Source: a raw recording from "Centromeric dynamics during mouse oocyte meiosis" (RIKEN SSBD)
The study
A collection of confocal time-lapses of mouse oocytes in meiosis, made to follow SUMO, PIAS ligases, Sgo2 and PP2A at centromeres, and centromeric cohesion.

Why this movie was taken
It is one of several recordings of oocytes expressing mEGFP-tagged PIAS1, PIAS2, PIAS3 or PIAS4; this one is PIAS4. The file name points to a Figure S1A. No strain, mutation or drug treatment is stated. Left panel: fluorescence, a maximum projection of 17 planes 1.5 µm apart, so depth is lost and objects at different heights overlap. Green is mEGFP-PIAS4; magenta is not named for this set and is probably H2B-mCherry (chromosomes). Right panel: transmitted light, middle plane only. 0.166 µm per pixel, field 43 µm. 220 frames, about 3.03 min apart, from 0 to 663.3 min; the meiotic stage at the first frame is not recorded. Jumps of the whole field are probably the microscope re-centring on the chromosomes. Images are smoothed, gamma 0.8, with one fixed contrast per channel for this movie, so a weak channel can show mostly background; bleaching is uncorrected. The recording was not chosen for what it shows and may be uneventful.

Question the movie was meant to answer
Where is mEGFP-PIAS4 in the oocyte, and does its location or brightness change over the recording relative to the chromosomes?

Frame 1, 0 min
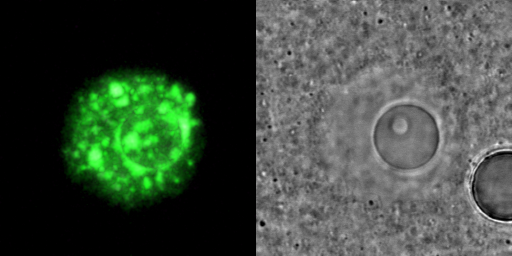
This is a fully grown mouse oocyte, still in prophase I arrest: the germinal vesicle, its large nucleus, is intact. In transmitted light it is a smooth zone about 23 µm across, free of the granules that fill the cytoplasm. Inside it sits an 11 µm nucleolus-like body, the dense, largely inactive nucleolus of such oocytes, with a small vacuole-like inclusion. The refractile sphere out in the cytoplasm is probably an oil droplet left by mRNA injection.

PIAS4 is a SUMO E3 ligase, which helps Ubc9 transfer SUMO to target proteins, many of them on chromatin. Here mEGFP-PIAS4 is strongly nuclear: its signal fills the germinal vesicle and drops sharply at the edge, leaving the cytoplasm nearly dark. Within the nucleus it concentrates in many foci and in an incomplete rim around the nucleolus. The patches over the nucleolus may lie on its upper or lower surface, since depth is collapsed. The second marker, probably H2B-mCherry, is weak and masked by PIAS4 in the overlay, but on its own it shows the same foci and rim patches: about nine in ten PIAS4 foci sit on a local excess of it, against about a third of random nuclear points. Most foci are therefore probably condensed chromatin carrying PIAS4. In other work, SUMO itself is enriched at pericentromeric heterochromatin and on the perinucleolar rim of such nuclei (PMC9194678).

When Cdk1 activity rises, oocytes normally dismantle this nucleus, condense their bivalents and build a spindle. The recording tests whether PIAS4 then stays with chromosomes or disperses.

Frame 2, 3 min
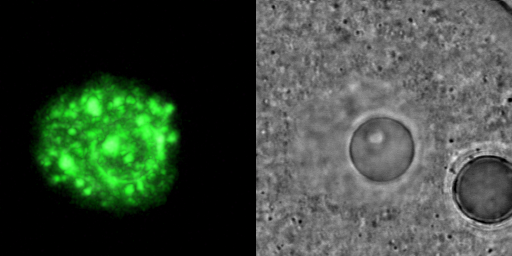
The oocyte is still in prophase arrest with a working nuclear barrier: PIAS4 remains confined to the germinal vesicle, the cytoplasm stays dark, and the nucleolus keeps its smooth outline and size. PIAS4 has not been clearly redistributed or dimmed.

The nucleus is being jostled, however. Most of the common shift is the field moving, but the nucleus also shifts about 2 µm relative to the oil droplet, and its PIAS4-filled outline turns more angular. In other work on mouse oocytes, actin-driven cytoplasmic stirring pushes and deforms the germinal vesicle; that is probably the cause here. Inside, the largest patch over the nucleolus moves about 1.5 µm relative to the perinucleolar rim, while the rim persists. The patch may be mobile, or the nucleolus and its attached material may be rolling slightly.

Two neighbouring large foci now look like one; with depth collapsed, overlap is as likely as fusion.

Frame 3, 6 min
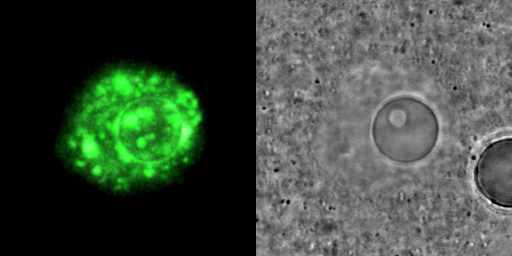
The oocyte remains in prophase arrest. PIAS4 stays inside the germinal vesicle with no clear change in brightness, the cytoplasm is still dark, and the nucleolus stays smooth and about 11 µm wide.

The nucleolus and its attached chromatin are probably rolling within the nucleus. Two thick PIAS4 patches on its rim travel about 15 to 20° in the same direction, and the patches over its face move the same way by 1 to 2 µm. The large foci farther out shift only about 1 µm. This favours rolling over a single mobile patch, though not as a simple flat turn: the vacuole-like inclusion does not follow the rim, and looks larger and sharper. Tilt or a slight focus change could explain this.

The PIAS4 rim is now a nearly complete thin circle, so PIAS4 probably coats a shell around the nucleolus; better alignment in projection, rather than new recruitment, may reveal it. The nuclear outline is still being remodelled: its angular side is rounder, consistent with continued cytoplasmic jostling.

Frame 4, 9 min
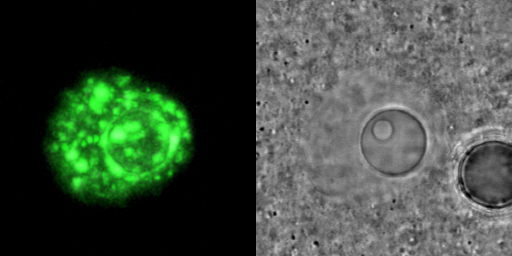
The oocyte is still in prophase arrest: the germinal vesicle keeps nearly all PIAS4 inside it, the cytoplasm remains dark, and the nucleolus stays smooth and round.

The nucleus is still being pushed and reshaped, with the nucleolus moving nearly 2 µm relative to the oil droplet while the tapered end of the nucleus becomes blunter. Cytoplasmic stirring remains the likely cause.

The nucleolus rolls less this time. The thick PIAS4 patches on its rim turn only about 5 to 10°, and the patches over its face largely keep their places. The vacuole-like inclusion now shifts roughly with the rim, which supports the whole body turning together. It looks larger, through a focus change or real growth.

Foci in the nucleoplasm rearrange more freely. The large focus far from the nucleolus now shows two lobes, and another probably resolves into two bodies, as expected if separate foci had overlapped in depth. Small foci stand apart more clearly, but one frame cannot show whether chromatin has begun condensing.

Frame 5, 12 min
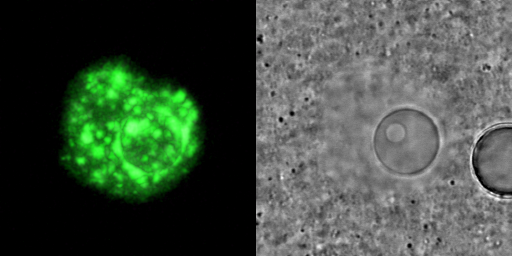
The oocyte remains in prophase arrest. PIAS4 stays confined to the nucleus, so the new notch in the nuclear outline, between the far cluster of foci and the nucleolus, is an indentation and not breakdown of the envelope.

This time the nucleolus moves through the nucleus. The large outer foci keep their distance from the oil droplet, whereas the nucleolus shifts about 2.4 µm relative to both, and the nuclear edge on its leading side bulges outward. Uneven pushing by cytoplasmic actin probably bends the nucleus, while its contents slide past one another instead of being held in a rigid frame.

The thick rim patches and the inclusion turn roughly 5 to 15° together, again supporting rotation of the whole nucleolus; patches over its face shift differently, suggesting some tilt. The inclusion has not enlarged further, which makes a focus change likelier than growth. The two-lobed focus has separated into two bodies about 3 µm apart. Nothing yet indicates chromosome condensation.

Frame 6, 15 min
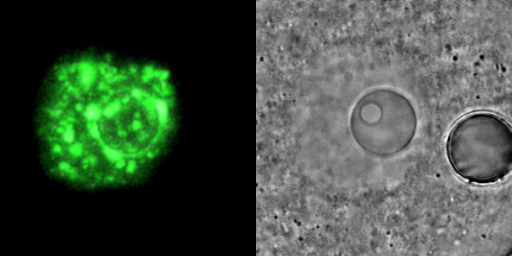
The oocyte is still in prophase arrest. The indentation in its nucleus has been largely pushed back out, leaving a flatter edge and a squarer outline, while PIAS4 stayed inside and the cytoplasm stayed dark. This recovery confirms that the notch was a reversible deformation, probably from uneven actin-driven pushing.

The nuclear contents keep sliding past one another: relative to the oil droplet, the nucleolus moves just over 1 µm one way and the large outer foci nearly 2 µm roughly the opposite way.

The nucleolus itself hardly turns. Its thick rim patches rotate less than about 10° and the inclusion keeps its place and size, yet the brightest PIAS4 patch over its face travels about 3 µm to its edge and separates further from its neighbour. A tilt large enough to carry it there should have rearranged the rim, so this patch is probably mobile on the nucleolar surface or free in the nucleoplasm, contrary to my earlier preference for rolling alone. PIAS4 shows no clear overall brightness change.

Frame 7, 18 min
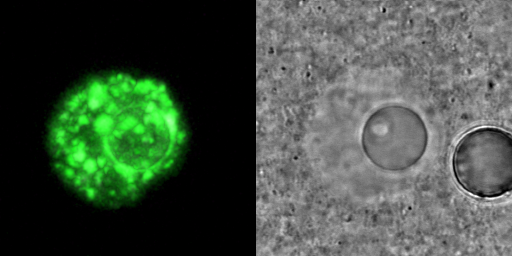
The oocyte is still in prophase arrest: its nuclear barrier holds PIAS4 inside the germinal vesicle, the cytoplasm stays dark, and the nucleolus keeps its smooth outline and width.

The nucleus has rounded up, losing its square corners, except where its envelope now runs nearly straight beside the nucleolus. Rounding within three minutes suggests a soft nucleus that relaxes once pushing eases, probably as the cytoplasmic actin forces change. The nucleolus moves about 1 µm toward the oil droplet, and the large outer cluster of foci comes about 1 µm closer to the nucleolus.

The thick PIAS4 patches on the rim turn less than about 10°, and the patch that reached its edge last time stays there, so its large displacement was a single step and not steady drift. The vacuole-like inclusion becomes smaller and blurred, which supports a shift through the focal plane over growth. PIAS4 foci look more crowded, but the nucleus's changed shape in projection could explain that without new recruitment or condensation.

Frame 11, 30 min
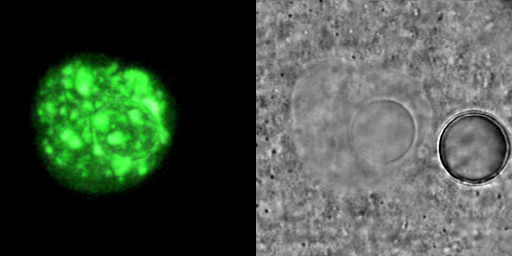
The oocyte is still in prophase arrest: PIAS4 stays inside the germinal vesicle without clear dimming, and the cytoplasm remains dark. A deep notch formed beside the nucleolus within three minutes, partly filled, reopened and is now shallow, so the envelope is probably being pushed repeatedly from outside and yielding elastically.

The nucleolus also turned. Its inclusion swung about 45° around its centre by 27 min, with a face patch moving the same way by several micrometres; the thick rim patches turned less, roughly 20°, and have partly turned back. The large PIAS4 patch at the nucleolar edge did not follow, supporting weak or no attachment.

By 30 min the nucleolus is much paler and its inclusion is no longer visible. Nucleolar dissolution often precedes envelope breakdown in mouse oocytes, but the width is still about 11 µm, and the nuclear edge and oil droplet sharpened together, so a focus change is likelier. The PIAS4 rim looks less even, which is worth following.

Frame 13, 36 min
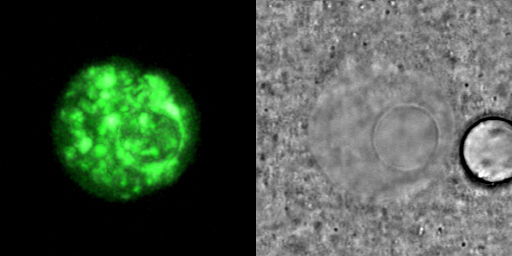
The oocyte is still in prophase arrest. PIAS4 stays nuclear without clear dimming, the cytoplasm remains dark, and the nucleolus keeps its sharp outline and 11 µm width, which weakens the case for its dissolution. Its inclusion has not reappeared even though the focal plane shifted again, so its fate is open.

Material on the nucleolus keeps shifting. At least two PIAS4 patches over its face slide together by about 2 µm away from the oil droplet, relative to the nucleolus, leaving the near face with only diffuse signal. The thick rim patches turn roughly 10 to 20°. An out-of-plane roll could explain both, though slippage against surrounding nucleoplasm is possible.

The nucleus is rounder but flattened on one side. The shallow notch now looks partly like a gap between foci, because dim PIAS4 bridges it; any indentation probably spans only some heights. Foci have moved into the formerly sparse end of the nucleus, consistent with continued stirring. Some look more strand-like, but this is not yet evidence of condensation.

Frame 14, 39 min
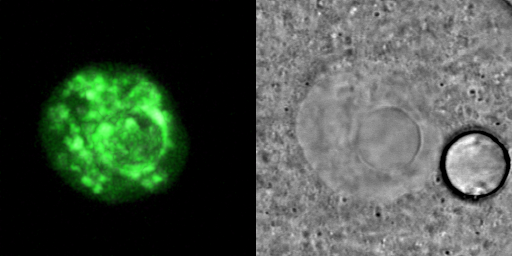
The nucleus is probably starting to lose its barrier, at the edge of exit from prophase arrest. PIAS4's total signal falls about 14% in three minutes while the H2B-like marker falls only about 2%, so neither focus nor a missed part of the nucleus explains it. The diffuse pool between foci falls by more than a quarter, whereas the brightest foci, close to the display ceiling, hardly dim. That difference opens the wide, dim gaps now separating clusters of foci: freely diffusing PIAS4 would leave first through pores beginning to leak, and chromatin-bound PIAS4 later. The cytoplasm still looks dark, but it is many times larger than the nucleus, so a small leak would barely show, and one interval cannot establish it.

Dim PIAS4 now fills the former notch, so the envelope there has probably been pushed back out. The nucleus also lies closer to the oil droplet, consistent with continued cytoplasmic jostling.

The nucleolus stays about 11 µm wide, its outline weaker on the side away from the droplet, with no clear sign of dissolution. Its thick rim patches turn no more than about 15°, yet a large patch beside it moves roughly 2 µm onto its edge and an elongated face patch is no longer distinct, which favours material shifting around the nucleolus over a simple roll.

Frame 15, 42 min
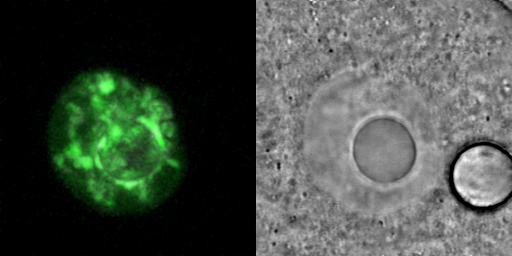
The oocyte has probably begun germinal vesicle breakdown: PIAS4 is leaking out of the nucleus. Its total signal falls by a further quarter or more in three minutes, to a little over 60% of its level at 36 min, while the H2B-like marker keeps about 97% of its strength. A focus jump or a stack that missed part of the nucleus would have dimmed both. Outside the nucleus, PIAS4 rises from almost nothing to a faint but measurable level, as expected if it escapes through an opening envelope and is diluted in a far larger cytoplasm. The diffuse pool has halved since 36 min, whereas foci and rim patches dim less, so chromatin probably holds PIAS4 back for a while.

With less overlap, the PIAS4 shell shows more clearly: a thin perinucleolar line joins thicker patches, including two short segments on the side away from the oil droplet. Some PIAS4 bodies beside it look like loops or short strands, and the H2B-like marker alone shows clumps and strands in the same places, so these are chromatin, perhaps starting to condense.

The clear nuclear zone is still in place, so the envelope leaks before it falls apart. The nucleolus, still about 10.6 to 11 µm wide with a smooth, sharp edge, shifts roughly 2 µm away from the droplet and does not yet dissolve; its inclusion stays hidden.

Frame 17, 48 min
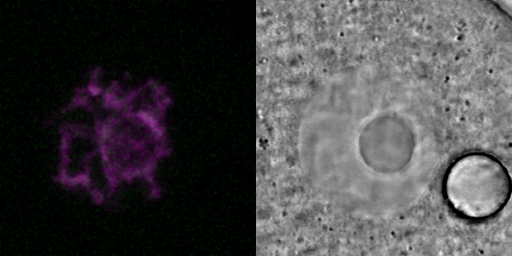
The oocyte has left prophase arrest and germinal vesicle breakdown is well under way. PIAS4's nuclear signal, already falling at 42 min, drops to about a third of its 36 min level by 45 min and to roughly a twentieth by 48 min. As it leaves, the surrounding cytoplasm brightens several-fold to a low, even haze. The H2B-like marker barely changes, which argues against bleaching or defocus. Loss inside with gain outside shows that PIAS4 escapes through a permeable envelope and is diluted in the much larger cytoplasm; some degradation cannot be excluded.

The clear nuclear zone remains, with a less distinct edge, so leakage precedes mixing with cytoplasmic granules. The nucleolus shrinks from about 10.6 to 9.5 µm and its outline softens, now favouring dissolution.

Loss of PIAS4 unmasks the second marker, probably H2B-mCherry, on strands and perinucleolar patches. These match the former thick PIAS4 rim patches. A weak PIAS4 pool, less than a tenth of the former chromatin signal, stays on the same strands and patches, so part of it was chromatin-associated and is retained when the freely diffusing protein leaves. The chromatin forms a network, with no separate bivalents yet.

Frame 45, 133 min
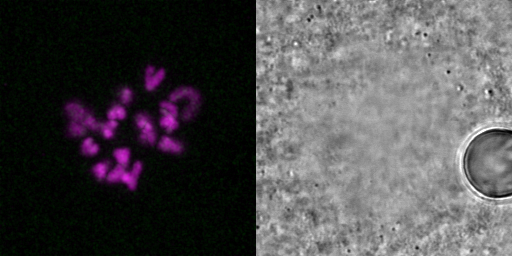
The oocyte has completed germinal vesicle breakdown and entered prometaphase I. The nucleolus collapses to a remnant about 5 µm across by 51 min, still ringed by chromatin, and it is gone by 55 min with the nuclear edge. By 64 min the chromatin network, more than 20 µm across, has contracted into a roughly 17 µm ball of thick rods. The H2B-like signal brightens as condensation packs chromatin more tightly. Separate bodies with paired lobes, V shapes and a curved loop resolve from 76 min onward; these are bivalents, homologues still joined by crossovers.

After this fast compaction the bivalents spread slowly, reaching about 22 µm across by 133 min, with a gap opening among them and no metaphase plate. In other mouse oocytes microtubules first form an apolar, spherical spindle and carry bivalents to its surface (PMC12457643); that is probably happening here, though microtubules are unlabelled. The surrounding granule-poor zone fits a forming spindle.

A weak PIAS4 pool stays on the chromosomes throughout, best seen with the chromosome marker set aside. It brightens as chromatin compacts, peaks around 85 to 90 min at about a tenth of the former nuclear level, then declines while the H2B-like signal still rises. Condensed bivalents therefore retain some PIAS4 and slowly lose it; bleaching may contribute. The pool is uneven along bivalents, but too noisy to assign to centromeres.

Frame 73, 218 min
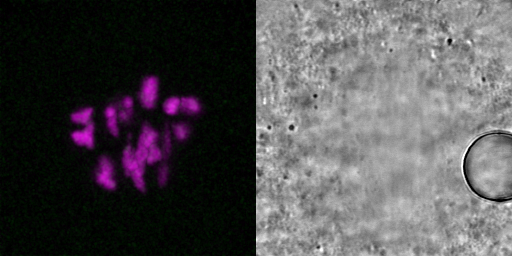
The oocyte is still in prometaphase I, but by 218 min its bivalents appear to come under directional pulling, probably as the spindle becomes bipolar. Until about 191 min they shuffle slowly around a central gap, resembling the prometaphase belt described around the spindle in other mouse oocytes (PMC12457643). By 203 min some lengthen, and by 218 min many are stretched roughly parallel, across the direction to the oil droplet, with several overlapping in the former gap. Opposing pulls on homologous kinetochores still joined by crossovers would produce this shape; spindle and kinetochores are unlabelled, and tilting or overlap could contribute.

Alignment is incomplete: one two-lobed body lies crosswise, and the group still spans about 22 by 19 µm, without a plate. The long-lasting curved loop is no longer recognisable, probably because that bivalent was straightened or turned.

The weak PIAS4 pool on the chromosomes fades by nearly half over this interval, while the H2B-like marker falls only about a tenth and the cytoplasmic haze stays level. PIAS4 is therefore probably still leaving chromosomes, or bleaching there, as they come under tension; nothing indicates new recruitment.

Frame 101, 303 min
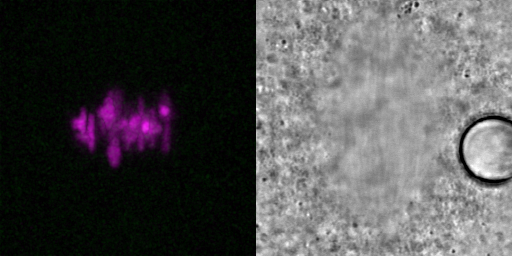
The oocyte is still in meiosis I and has made its spindle effectively bipolar: its bivalents are bioriented, stretched and gathering at the equator. By 233 min, many lie as long parallel rods, and fine striations appear along the same axis in the elongated granule-poor zone. These are probably spindle microtubules, supporting my earlier reading of directional pulling.

Congression is uneven. Two compact bodies sit toward opposite poles, about 25 µm apart at 245 min, while the rest form a band between them. The lower one closes on the band by 270 min and is then no longer separate. From 276 min another compact body stands off on the upper side and joins by 288 min, and the original upper body reaches the band's edge by 291 min. Late bivalents also biorient one by one: a bent body at the band's flank straightens within about ten minutes, from 264 min, into a rod of about 9 µm along the spindle axis. Some rods reach 11 to 13 µm before many shorten, leaving a crowded band about 17 µm wide by 303 min, with one body still protruding toward a pole. Crossovers and arm cohesion probably still hold homologues together against the pull, as no two separating sets appear.

The PIAS4 signal on chromosomes levels off at about a third of its 90 min peak. It now keeps a fixed, small proportion of the H2B-like signal, so bleed-through from that marker could supply much of what remains; no recruitment accompanies this strong stretching.

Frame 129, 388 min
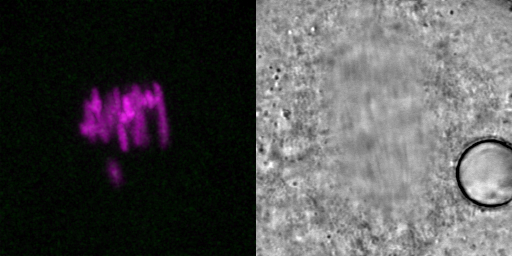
The oocyte remains in metaphase I, still without anaphase: stretched bivalents hold a band about 15 µm wide between unlabelled poles, now marked by clearer, probably microtubule-based striations. A long rod at the band's edge stays stretched for nearly an hour, so its homologues are probably bioriented and still linked.

Two bodies leave the band in opposite directions. A tiny upper speck, visible at 345 min, moves about 7 µm beyond the band by 373 min, then disappears, probably out of the imaged depth. A larger body lies apart toward the opposite pole from 360 min and stays there. Both lie roughly on the line of a bivalent stretched to about 15 µm at 330 min, so one bivalent may have split or lost a fragment; their unequal sizes also allow unrelated chromosomes. The congression I described was therefore not lasting for all chromosomes.

The band shifts gradually about 6 µm along the spindle axis relative to the oil droplet, possibly early actin-driven migration toward the cortex, unless the droplet drifts. The faint PIAS4-channel signal on chromosomes stays at its low level, in constant proportion to the H2B-like marker, so neither loss nor recruitment is evident and bleed-through cannot be excluded.

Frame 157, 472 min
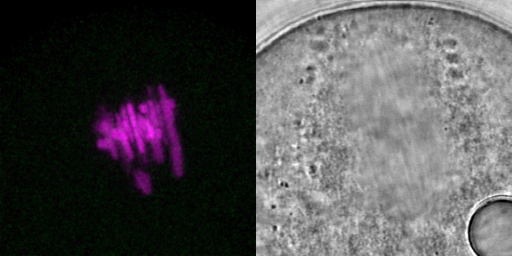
The oocyte remains in metaphase I but is moving its spindle toward the cortex. The chromosome band travels from about 9 to 17 µm from the oil droplet along the spindle axis, most of it by 457 min. Relative to the surrounding cytoplasmic granules it advances about 6 µm toward the cortex, so this is the spindle moving through the cytoplasm and not droplet drift. Since about 415 min the cortex has come about 4 µm nearer the band, to roughly 20 µm. Such migration is actin-driven in mouse oocytes. Rods and striations also tilt together by about 10°.

Tension persists without anaphase: the edge rod reaches about 15 µm, though two overlapping bivalents could contribute. The stray lower body nears the band around 445 min but is apart again by 472 min. An upper speck reappears briefly at 415 min, so a small stray fragment or chromosome probably persists.

The faint PIAS4-channel signal on chromosomes stays close to its low plateau, edging up by about a tenth. A dim cytoplasmic haze, stopping at the cell edge, rises by about a fifth, suggesting dispersed PIAS4, perhaps still being made from injected mRNA, or autofluorescence.

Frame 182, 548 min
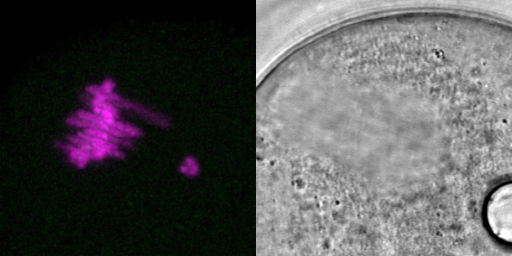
The oocyte is still in metaphase I, but its whole spindle has swung round. After little turning until 497 min, the bivalents and striated clear zone rotate together by roughly 50 to 55° by 548 min, while the cytoplasmic granules turn only about 15°. The spindle also slides: the band travels about 9 µm through the cytoplasm, mostly sideways beneath the cortex. It is now about 17 µm from the cortex, down from 20, and the pole away from the droplet points toward a different stretch of cortex. Uneven actin-driven forces during migration could produce this turn and slide.

Most bivalents remain stretched along the turning axis, and the long edge rod stays unsplit though dimmer, probably leaving the imaged depth. There is still no anaphase.

The stray body blurs, is not separately visible at 509 min, then reappears and moves from about 11 to 16 µm from the band between 524 and 548 min, reaching the droplet-side end of the spindle and becoming more compact. It probably lacks opposing pull, as a chromosome attached to one pole would.

The PIAS4-channel signal on the chromosomes rises about 1.6-fold, more than the H2B-like marker, which gains less than a fifth, so constant bleed-through cannot explain it. The cytoplasmic haze rises too. Chromosomes may be regaining a little tagged PIAS4 as more is made, although a spindle nearing the cell surface could also become easier to image.

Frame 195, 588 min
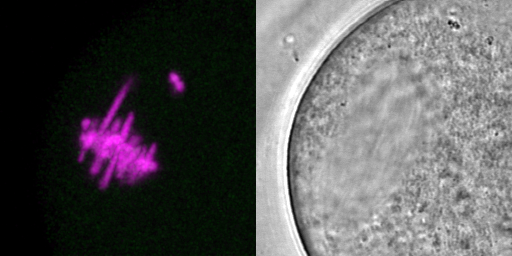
The oocyte is still in metaphase I, and its spindle keeps swinging at a fairly steady rate. Stretched bivalents, striations and the long axis of the clear zone turn together by about 80 to 85°, in the opposite sense on screen to a clock's hands. The cytoplasmic granules hardly rotate, so this is mostly the spindle turning within the cytoplasm. The band also slides about 10 µm through the cytoplasm, passing along beneath the cortex, and its distance to the cortex falls from about 17 to 14 µm. The spindle pointed steeply at the cortex and now lies much closer to parallel with it, probably because unbalanced actin-driven forces push it sideways.

The stray body is carried round at the same pole, about 15 to 16 µm from the band, which supports attachment to that pole. It now shows two lobes, possibly a single homologue with two sister chromatids. The long edge rod brightens again, supporting depth, not loss, as the cause of its dimming.

No anaphase is seen. PIAS4-channel signal on the chromosomes gains about another quarter, against about an eighth for the H2B-like marker, so the small late rise continues, along the whole band and on the stray body alike.

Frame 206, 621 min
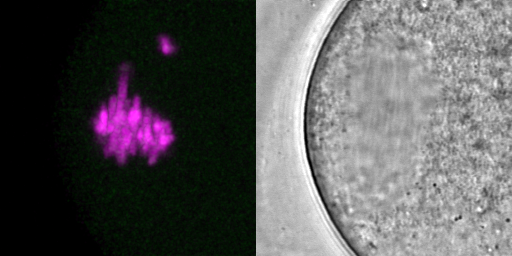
The oocyte is still in metaphase I, and its spindle has slowed and come to lie almost parallel to the nearest cortex. Long bivalents and microtubule-like striations turn only about 20 to 25° further in the same sense, mostly before 594 min and again after 615 min, with little turning between. The band stays about 14 µm from the cell edge but slides about 4 µm along it through the cytoplasm, so approach to the cortex has stopped while sideways drift continues more slowly; the actin-driven forces are probably closer to balance.

The stray body swings with the spindle at the same pole, about 15 µm from the band, further supporting one-sided attachment. Its blurring and dimming probably reflect depth.

Individual rods become harder to separate and several bright clumps appear, through shortening or rolling into overlap. The edge rod still reaches poleward, so tension persists. Nearly 9.5 h after envelope breakdown, anaphase would often be near or under way in other mouse oocytes. The stray body may be prolonging checkpoint signalling, but oocytes commonly divide despite a rare misaligned chromosome and probably need several tensionless kinetochores to hold them back (PMC3898714), so it may not be the sole cause.

Chromosomal PIAS4 signal edges up by about another tenth, with the haze, and shows no sharp recruitment.

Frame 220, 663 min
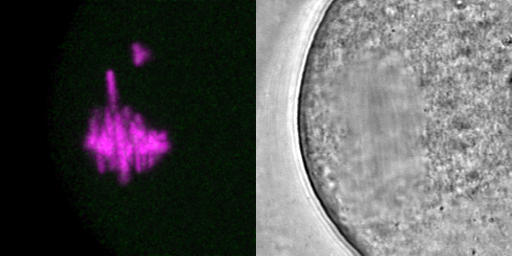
The oocyte ends the recording still in metaphase I, over 10 h after envelope breakdown. Its bivalents remain stretched across one band and no homologue sets separate. The stray chromosome could be contributing to checkpoint signalling. Light damage or PIAS4 overexpression could also delay anaphase, but two sibling oocytes with the same tag and recording schedule separated their homologues about 7 and 10 h after their own breakdown, so neither blocks anaphase outright.

The spindle rocks instead of turning steadily: chromosomes and stray body swing back about 5 to 10° by 636 min, then about 10 to 20° in the earlier sense, mostly by 648 min, and then nearly stop. The axis ends almost parallel to the cortex, with the band still about 14 µm from the edge, so cortical approach has stalled.

Most bright clumps resolve into parallel rods, favouring overlap over the shortening I considered. The edge rod sharpens and can be traced about 15 µm through the band at 657 min, so tension probably persists. The stray body, now V-shaped or three-pointed, keeps its polar position, compatible with splayed chromatid arms.

PIAS4 therefore concentrates in the prophase nucleus and mostly disperses at envelope breakdown. A weak chromosomal pool remains, fades to a low plateau and rises again late. At the end it stands at about a tenth of the prophase chromatin level, nearly three times its metaphase minimum, where the H2B-like marker has risen about 1.6-fold.

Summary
This mouse oocyte begins in prophase I arrest, with PIAS4 confined to its germinal vesicle, in foci and a perinucleolar shell that mostly coincide with the H2B-like chromatin marker. The nucleus is repeatedly dented and recovers, probably through actin-driven cytoplasmic stirring, while its contents shift. PIAS4 begins to fall at about 39 min and almost all has left by 48 min, while the cytoplasm brightens faintly and the H2B-like signal hardly changes. The nucleolus shrinks to about 5 µm by 51 min and is gone by 55 min.

The chromatin network compacts into bivalents, which spread by 133 min, stretch in parallel from about 218 min and form a crowded band by 303 min. The spindle, inferred from striations, pulls homologues that are probably still joined by crossovers and arm cohesion. One body strays toward a pole from 360 min. The spindle moves about 6 µm through the cytoplasm toward the cortex between 388 and 472 min. After 497 min it swings through nearly half a turn, sliding some 20 µm along beneath the cortex, and ends almost parallel to it. No anaphase occurs by 663 min.

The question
Largely answered. PIAS4 is strongly nuclear until 36 min, on chromatin foci, around the nucleolus and diffusely between them. Between 39 and 48 min the nucleus loses about 95% of it; the diffuse pool falls first and the cytoplasm rises as it leaves, so the main cause is escape and dilution, though some degradation cannot be excluded. A weak pool stays on the chromosomes: about a tenth of the prophase level at 85 to 90 min, falling to a plateau of about 4% from 240 to 400 min, then rising nearly threefold by 663 min, along with the cytoplasmic haze. The fall and late rise exceed changes in the H2B-like marker, so constant bleed-through cannot explain them, but bleed-through may supply much of the plateau. Bleaching, continued translation and better imaging near the cell surface may shape the curve. The weak signal is too noisy to say whether it is centromeric, and this oocyte shows no anaphase or later stages.

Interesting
1. PIAS4 leaves while the clear nuclear zone persists, and the diffuse pool goes before the foci, so the envelope becomes permeable before cytoplasm mixes in and chromatin retains PIAS4 longer. The order is well supported; whether binding is also weakened, for instance by Cdk1, is a guess. Co-image an inert nuclear protein and use FRAP to test binding before breakdown.

2. A stray body stays near one pole for hours while anaphase is absent. It may be a prematurely separated homologue contributing to checkpoint signalling, but mouse oocytes often divide with a rare misaligned chromosome (PMC3898714), and two sibling PIAS4 oocytes entered anaphase about 7 and 10 h after breakdown. Persistence is clear; identity and causation are speculative. Label kinetochores and Mad2, inhibit Mps1, and compare uninjected, tag-only and less illuminated oocytes.

3. The spindle swings nearly half a turn while most of the cytoplasm turns only about 20°, carrying the stray body to the opposite side, and stops about 14 µm from the cortex. Unbalanced actin forces are plausible. The rotation and slide are well supported, their cause is not. Image actin and spindle poles, then acutely inhibit formin-2 or Arp2/3.

